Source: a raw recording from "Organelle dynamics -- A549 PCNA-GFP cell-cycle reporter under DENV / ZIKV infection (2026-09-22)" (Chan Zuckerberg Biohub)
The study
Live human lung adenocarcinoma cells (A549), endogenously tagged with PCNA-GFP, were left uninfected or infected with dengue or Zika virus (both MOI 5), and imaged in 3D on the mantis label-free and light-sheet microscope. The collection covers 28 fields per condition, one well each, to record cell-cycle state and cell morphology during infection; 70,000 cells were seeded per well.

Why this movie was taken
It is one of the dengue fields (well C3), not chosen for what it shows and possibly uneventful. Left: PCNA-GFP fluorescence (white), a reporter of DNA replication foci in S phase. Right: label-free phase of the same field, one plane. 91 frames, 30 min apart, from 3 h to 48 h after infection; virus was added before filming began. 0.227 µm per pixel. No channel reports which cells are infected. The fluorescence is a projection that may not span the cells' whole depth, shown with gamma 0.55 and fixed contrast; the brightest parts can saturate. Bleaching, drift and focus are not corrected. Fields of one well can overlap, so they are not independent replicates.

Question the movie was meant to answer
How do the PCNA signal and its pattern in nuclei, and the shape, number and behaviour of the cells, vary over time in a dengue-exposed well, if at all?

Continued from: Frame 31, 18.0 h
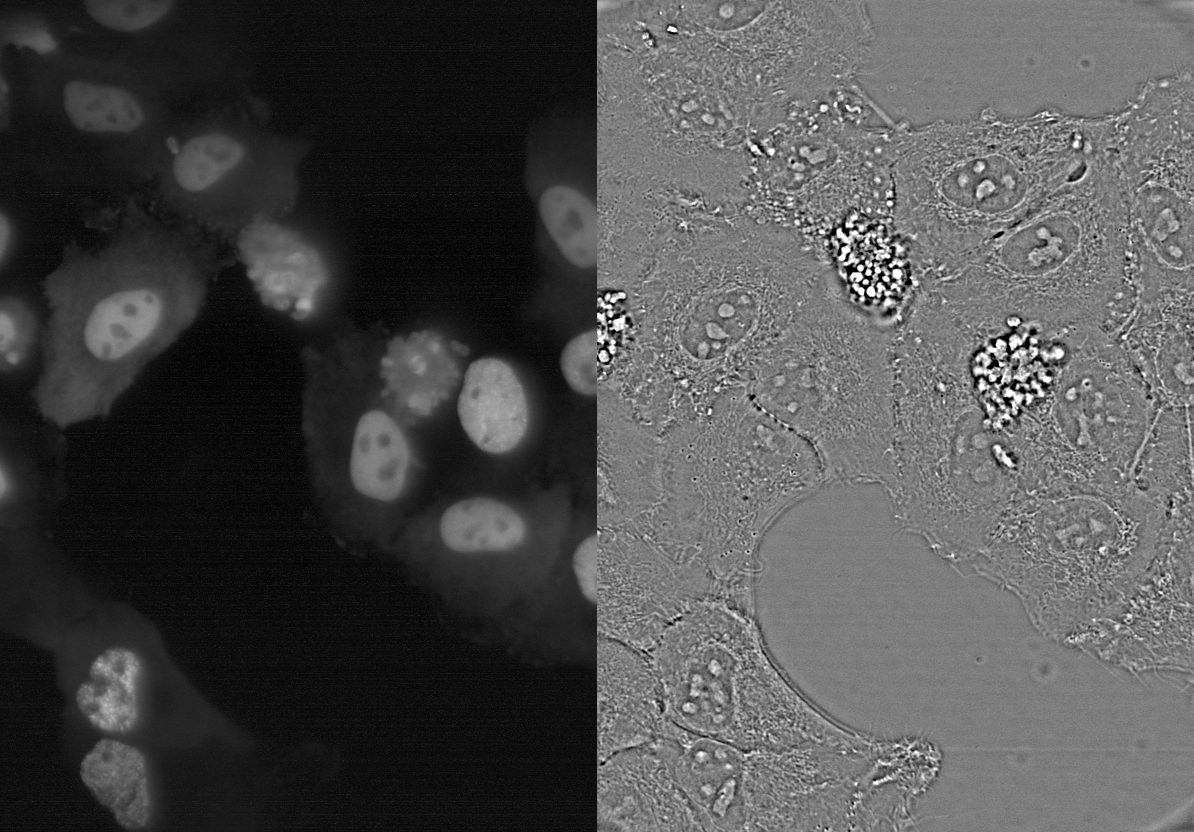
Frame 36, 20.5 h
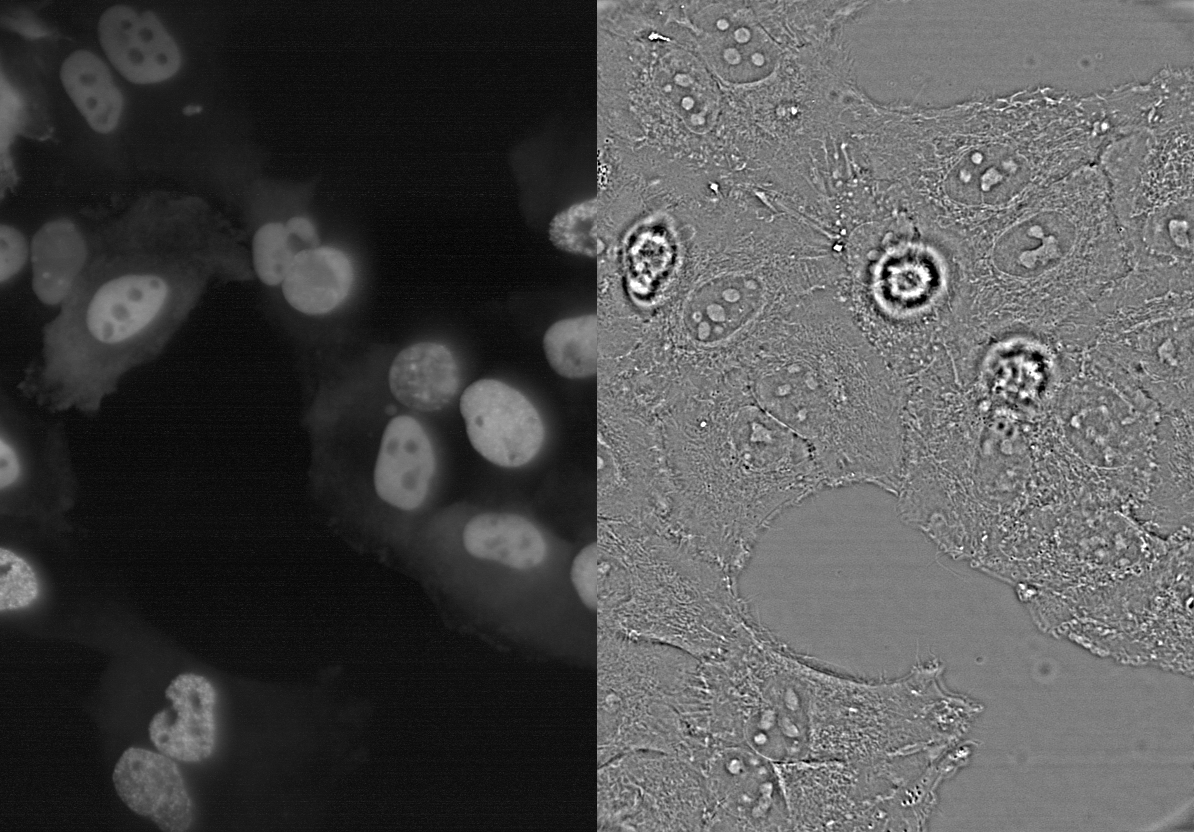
The three dying cells pass from active blebbing to rounded remains, with no sign of recovery. The two central ones smooth into spheres between 19.0 and 19.5 h, and the edge cell follows by about 20.0 h. Blebbing needs actomyosin contraction, so its end probably reflects failing energy supply or cytoskeleton, with swelling. All three keep PCNA inside, which argues against gross membrane rupture so far; one turns granular by 20.5 h.

A living neighbour's nucleus, oval until 19.5 h, becomes lobed against the upper corpse by 20.0 h. Its cell may be pressing on or engulfing the remains, as epithelial cells can do elsewhere, but early injury to that cell is also possible.

No new cell starts dying, and the cycle continues. A smooth nucleus at the far edge gains foci by 19.5 h, so it enters S phase; the lower pair is still replicating. The cluster's two companions remain smooth about 15 h after division, which increasingly suggests prolonged G1 or quiescence. Infection remains unassigned.

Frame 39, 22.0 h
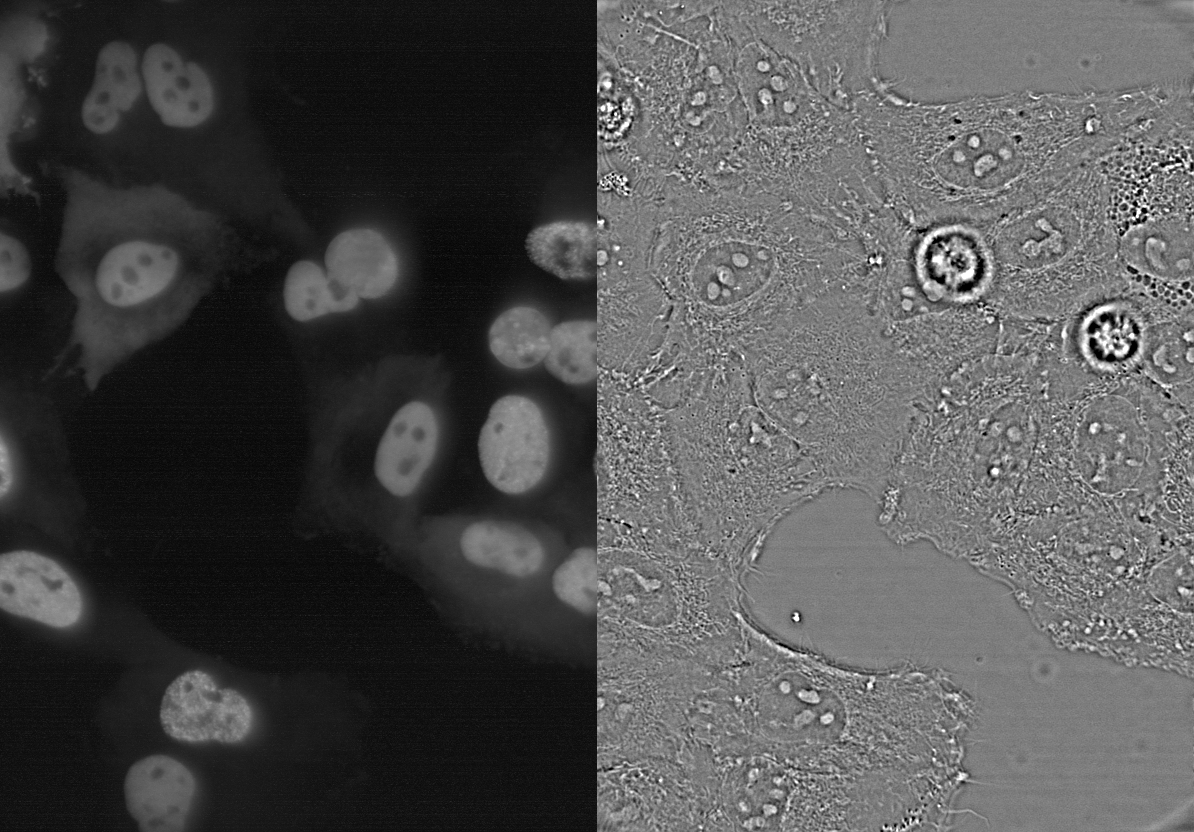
The three dead cells remain rounded, and no new cell dies, so the 17.5 h cluster has not begun a continuing wave of death here. The edge corpse looks larger and dimmer in PCNA by 21.0 h, which may mean swelling and leakage, but it then reaches the field edge. The granular corpse retains patchy PCNA while being carried away from its former neighbours. The lobed nucleus changes shape as the other corpse shifts, yet keeps smooth PCNA and clear nucleoli; this favours mechanical pressing or engulfment over early injury.

Replication still ends normally: an edge nucleus loses its foci between 20.5 and 21.0 h, and the lower nucleus of the bottom pair between 21.5 and 22.0 h. Its partner is still replicating.

As an S-phase cell at the opposite edge comes further into view, it shows cytoplasm packed with vesicles around a still punctate nucleus. These could be lipid droplets or vacuoles; dengue alters lipids and ER in other work, but phase cannot identify them or the infection.

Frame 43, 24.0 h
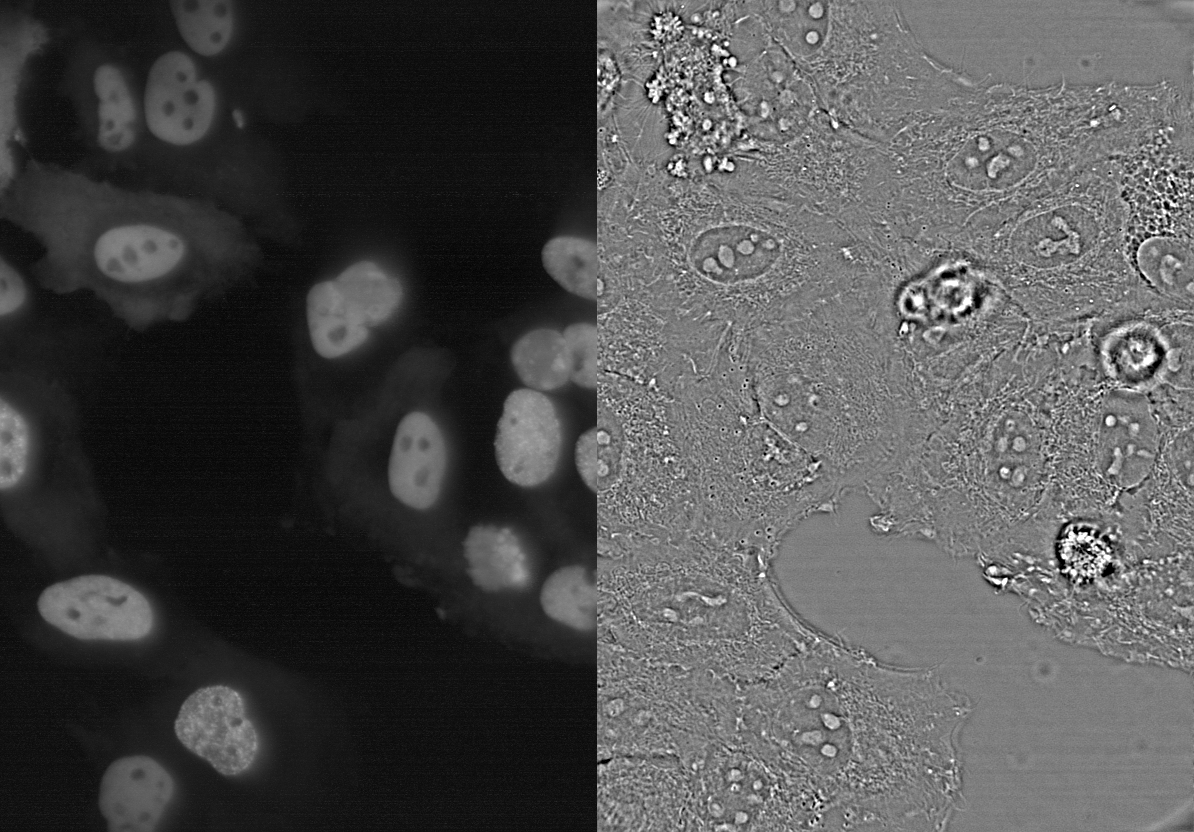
Two more cells start to die, so the pause after the 17.5 h deaths did not last. A cell with smooth PCNA beside the gap looks normal at 23.0 h. By 23.5 h its nucleus is a shrunken bright mass under blebs, and by 24.0 h PCNA fills a compact blebbed body that trails retraction fibres, the same apoptosis-like sequence as before. At 24.0 h a dimly tagged cell near the top, one of the daughters of the 16.5 h mitosis, erupts in blebs; its nucleus has narrowed but still holds PCNA, so it is probably at an earlier step. The timing fits growing viral or stress damage, but neither cell can be called infected.

The corpse against the lobed nucleus, which belongs to the other daughter, loses its spherical shape from 23.0 h and moulds around that nucleus, fitting squeezing or engulfment.

Replication looks irregular. The vesicle-packed cell loses its fine foci between 22.5 and 23.0 h, only about 3.5 h after they appeared and with no coarse late stage, so it may have stopped rather than finished S phase. The cluster nucleus that became smooth at 17.0 h again shows dense fine foci at 22.5 to 23.5 h. That could be restarted replication, repair, or sites re-entering the imaged depth. The lower pair's upper nucleus still replicates.

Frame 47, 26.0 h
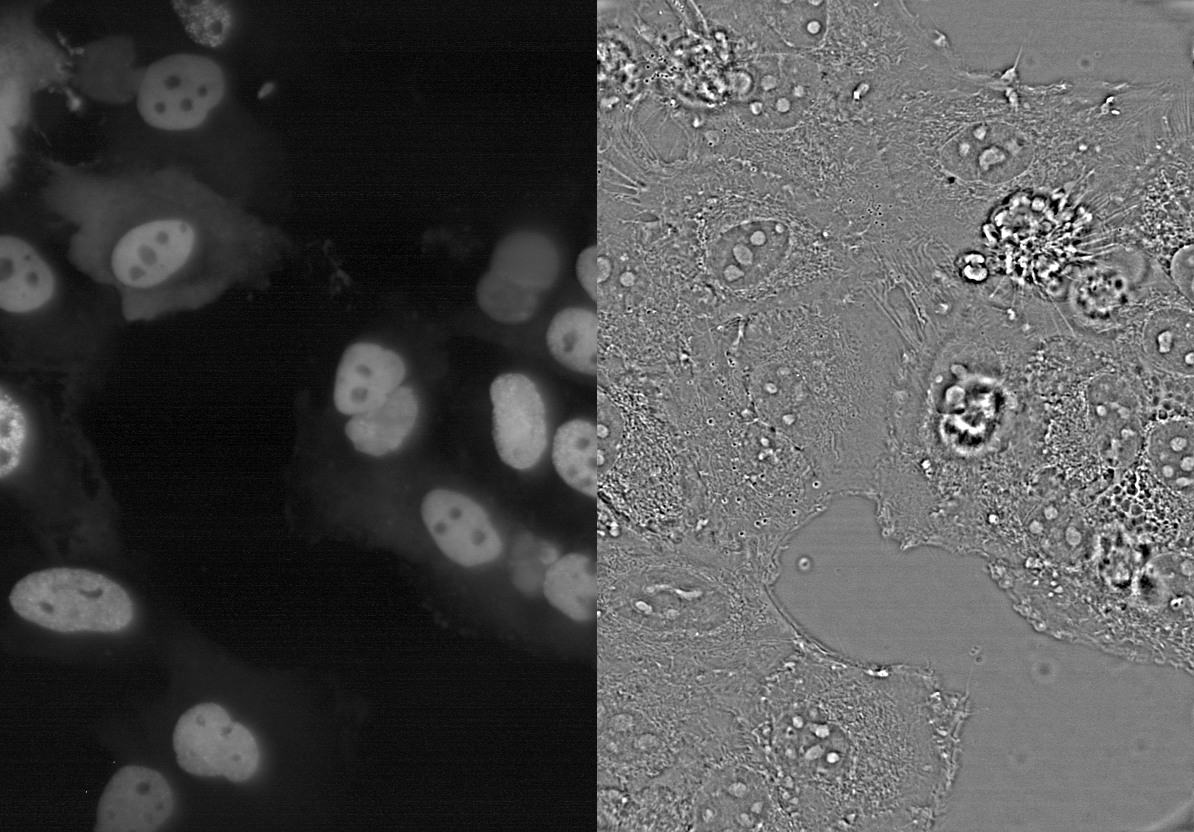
Cell death continues: a sixth cell, with little or no detectable PCNA, looks normal in phase at 25.0 h and erupts in blebs by 25.5 h, so strong tagging is not required. Dengue stress is plausible but unproven.

Both cells dying at 24.0 h progress. PCNA forms small rings at 24.5 to 25.0 h, perhaps around condensed chromatin fragments, then turns diffuse and dim by 25.5 h, suggesting leakage or breakdown. The older granular corpse grows a smooth balloon at 25.5 h while dimming, fitting late membrane failure. The corpse beside the lobed nucleus travels with it, and by 26.0 h phase shows an arc around the remains, which favours engulfment.

A second cell fills with vacuoles: between 25.0 and 26.0 h a honeycomb spreads through the cytoplasm around a finely granular nucleus near the first vesicle-packed cell, so this is not one cell's oddity.

Cycling persists too. A reporter-poor cell at the corner rounds up on retraction fibres at 24.5 h and is flat again by 25.0 h, probably a mitosis. The lower pair's upper nucleus becomes smooth between 25.5 and 26.0 h, ending roughly 8 h of S phase, while a top-edge nucleus gains foci by 25.0 h, entering S phase. The pair's lower nucleus, smooth since 22.0 h, turns granular again at 25.0 to 25.5 h only, perhaps repair or a change of imaged depth.

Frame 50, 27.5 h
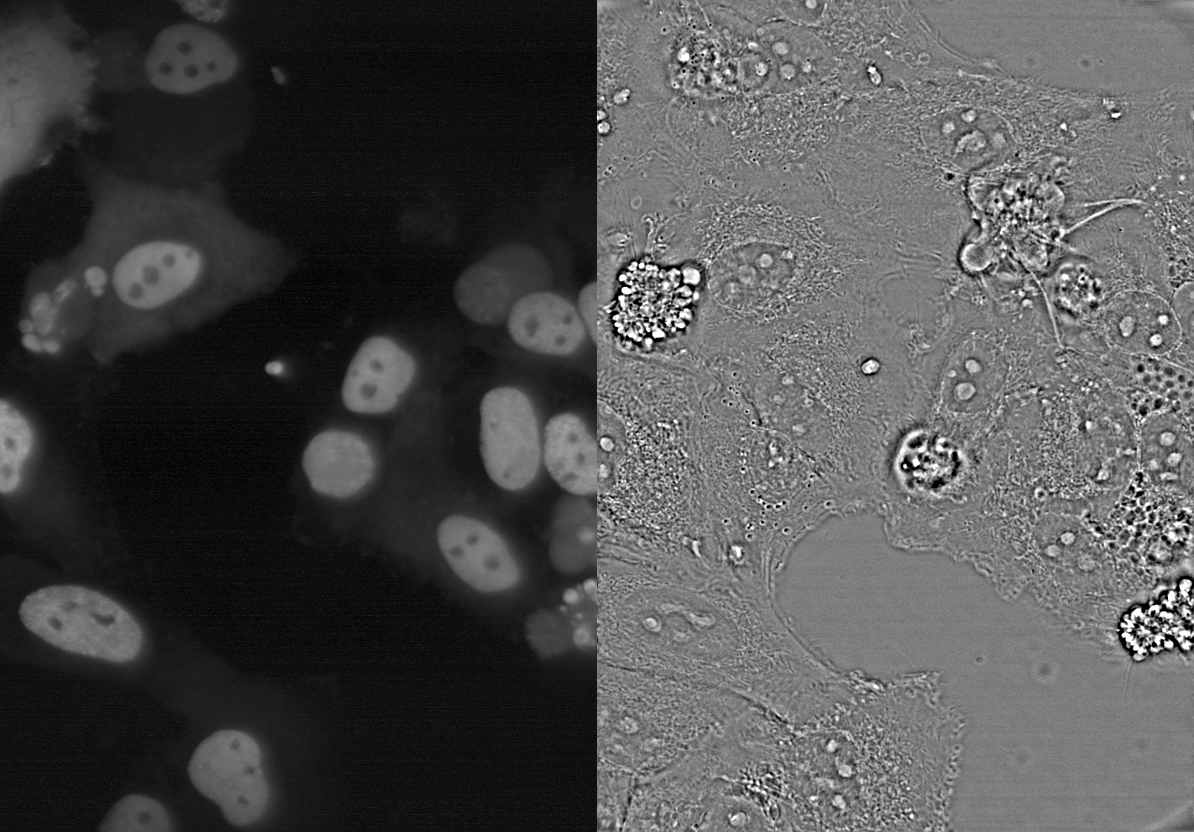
Cell death is gaining pace: a seventh and an eighth cell commit between 26.5 and 27.0 h, making five new deaths in about four hours. Both had smooth PCNA, so neither was in S phase. By 27.0 h their nuclei have shrunk and phase shows dense blebs; by 27.5 h PCNA sits in separate bright bodies, fitting apoptotic fragmentation. Rising damage from dengue is plausible, as is cumulative light stress. The reporter-poor sixth cell now has fewer, larger blebs on retraction fibres.

The corpse separates from the lobed nucleus by 27.5 h, and that nucleus returns to a smooth oval, so its deformation was mechanical. Whether the corpse lies in an engulfing vacuole or merely against the cell is unclear.

Cells that have left S phase are not dividing. The lower nucleus of the bottom pair, which ended S phase near 22.0 h, remains in interphase over 5 h later, and the elongated edge nucleus that lost its foci by 21.0 h is also undivided, against G2 lengths of 1.5–3 h earlier. This is a first hint of G2 delay, in two cells. A bright nucleus at the same edge, punctate since about 21.5 h, loses its foci by 27.0 h.

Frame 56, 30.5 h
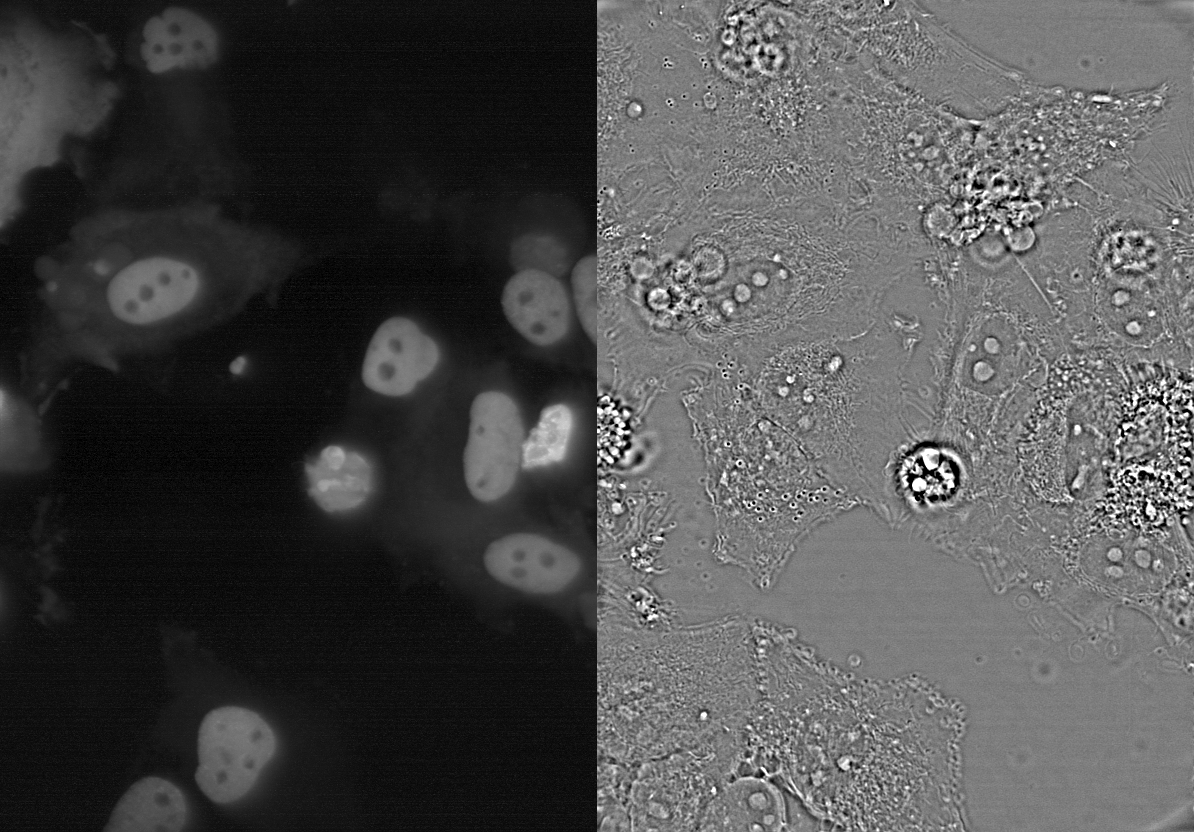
Death spreads further: at least two more cells collapse. The cell at the field edge, whose foci had gone by 27.0 h, keeps a bright, angular nucleus until 29.0 h, then blebs as that nucleus disappears by 29.5 h. By 30.5 h the nucleus of the second vacuolated cell has shrunk to a bright mass under dense blebs. Its PCNA was still finely granular at 30.0 h, so it probably died in S phase. Its cytoplasm had been full of vacuoles for about 5 h, which suits viral or metabolic stress without identifying dengue.

The two cells that died at 27.0 h lose their bright PCNA bodies by 28.5 to 29.0 h and become dim balloons or collapsed remains, fitting secondary membrane failure. The round central corpse instead keeps its PCNA, now condensing into spots.

A reporter-poor cell still divides: beside the blebbing corpse near the top it contracts on retraction fibres at 29.5 h, with a probable chromosome plate, and by 30.5 h two nuclei with nucleoli flank the corpse.

PCNA-positive cells do not follow. The bottom pair's lower nucleus, partly cropped, stays smooth 8.5 h after S phase, strengthening the case for G2 delay; its partner is also smooth, 4.5 h after its own.

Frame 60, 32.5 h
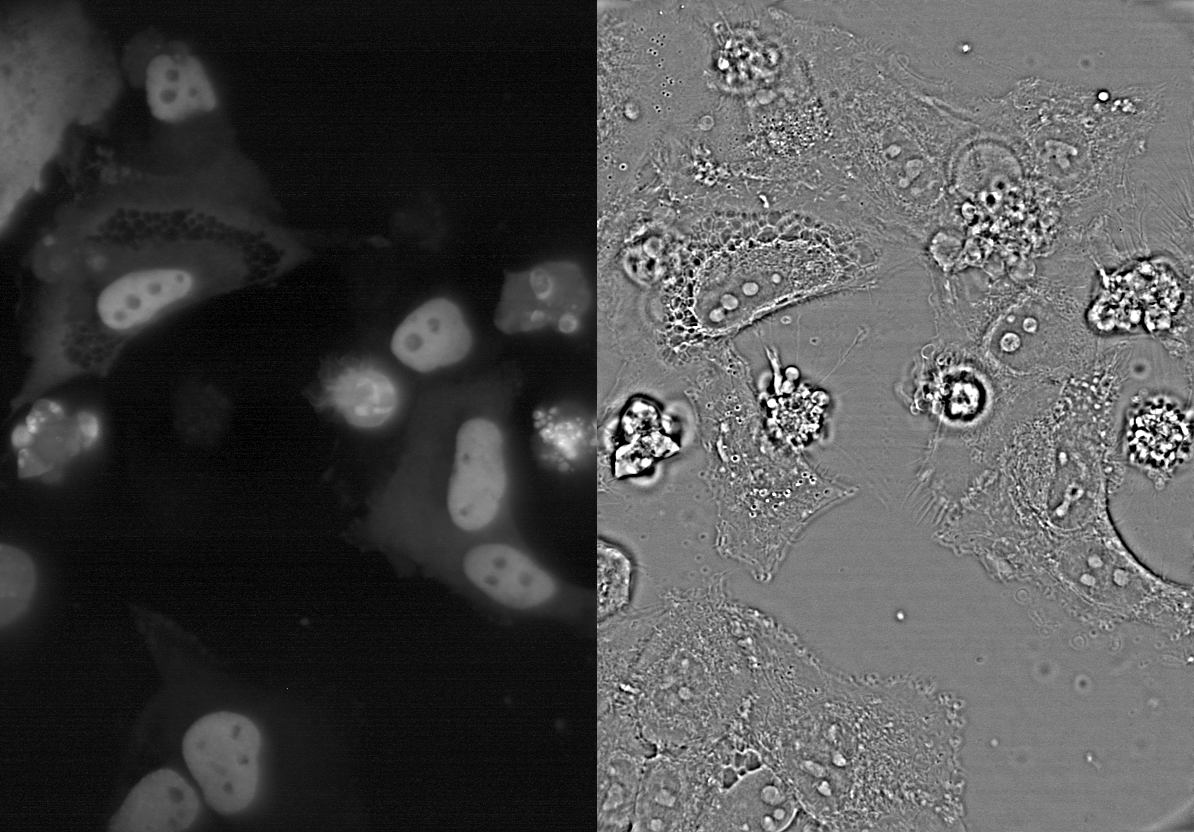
Death and division run side by side, and another living cell starts to vacuolate. Beside a corpse near the field edge, a smooth, focus-free nucleus is intact at 31.0 h. By 31.5 h its PCNA is compacted and bright, by 32.0 h it sits in separate fragments and rings, and by 32.5 h it is mostly diffuse: the same apoptosis-like sequence, completed in about 1.5 h. A reporter-poor cell next to the gap erupts in blebs by 32.0 h. The second vacuolated cell's nucleus fragments too, and its neighbours border the space it vacated with a smooth, probably tensioned, arc.

At the opposite edge a reporter-poor cell is in mitosis at 31.0 h, rounded on long retraction fibres with a metaphase plate visible in phase. By 31.5 h the area is covered by spreading cytoplasm, and a daughter with nucleoli is visible by 32.0 to 32.5 h. Some cells in this well therefore still complete division.

The lagging pair's smooth daughter, which has shown no replication foci since its birth near 4 h, fills with vacuoles from 31.5 h. They exclude its cytoplasmic PCNA and form a perinuclear honeycomb by 32.5 h, while its nucleus narrows but stays smooth. Swollen ER is plausible, since flaviviruses remodel ER in other work [PMC6971992], but endosomal swelling or general stress also fits, and nothing marks the compartment. No PCNA-positive nucleus shows clear foci.

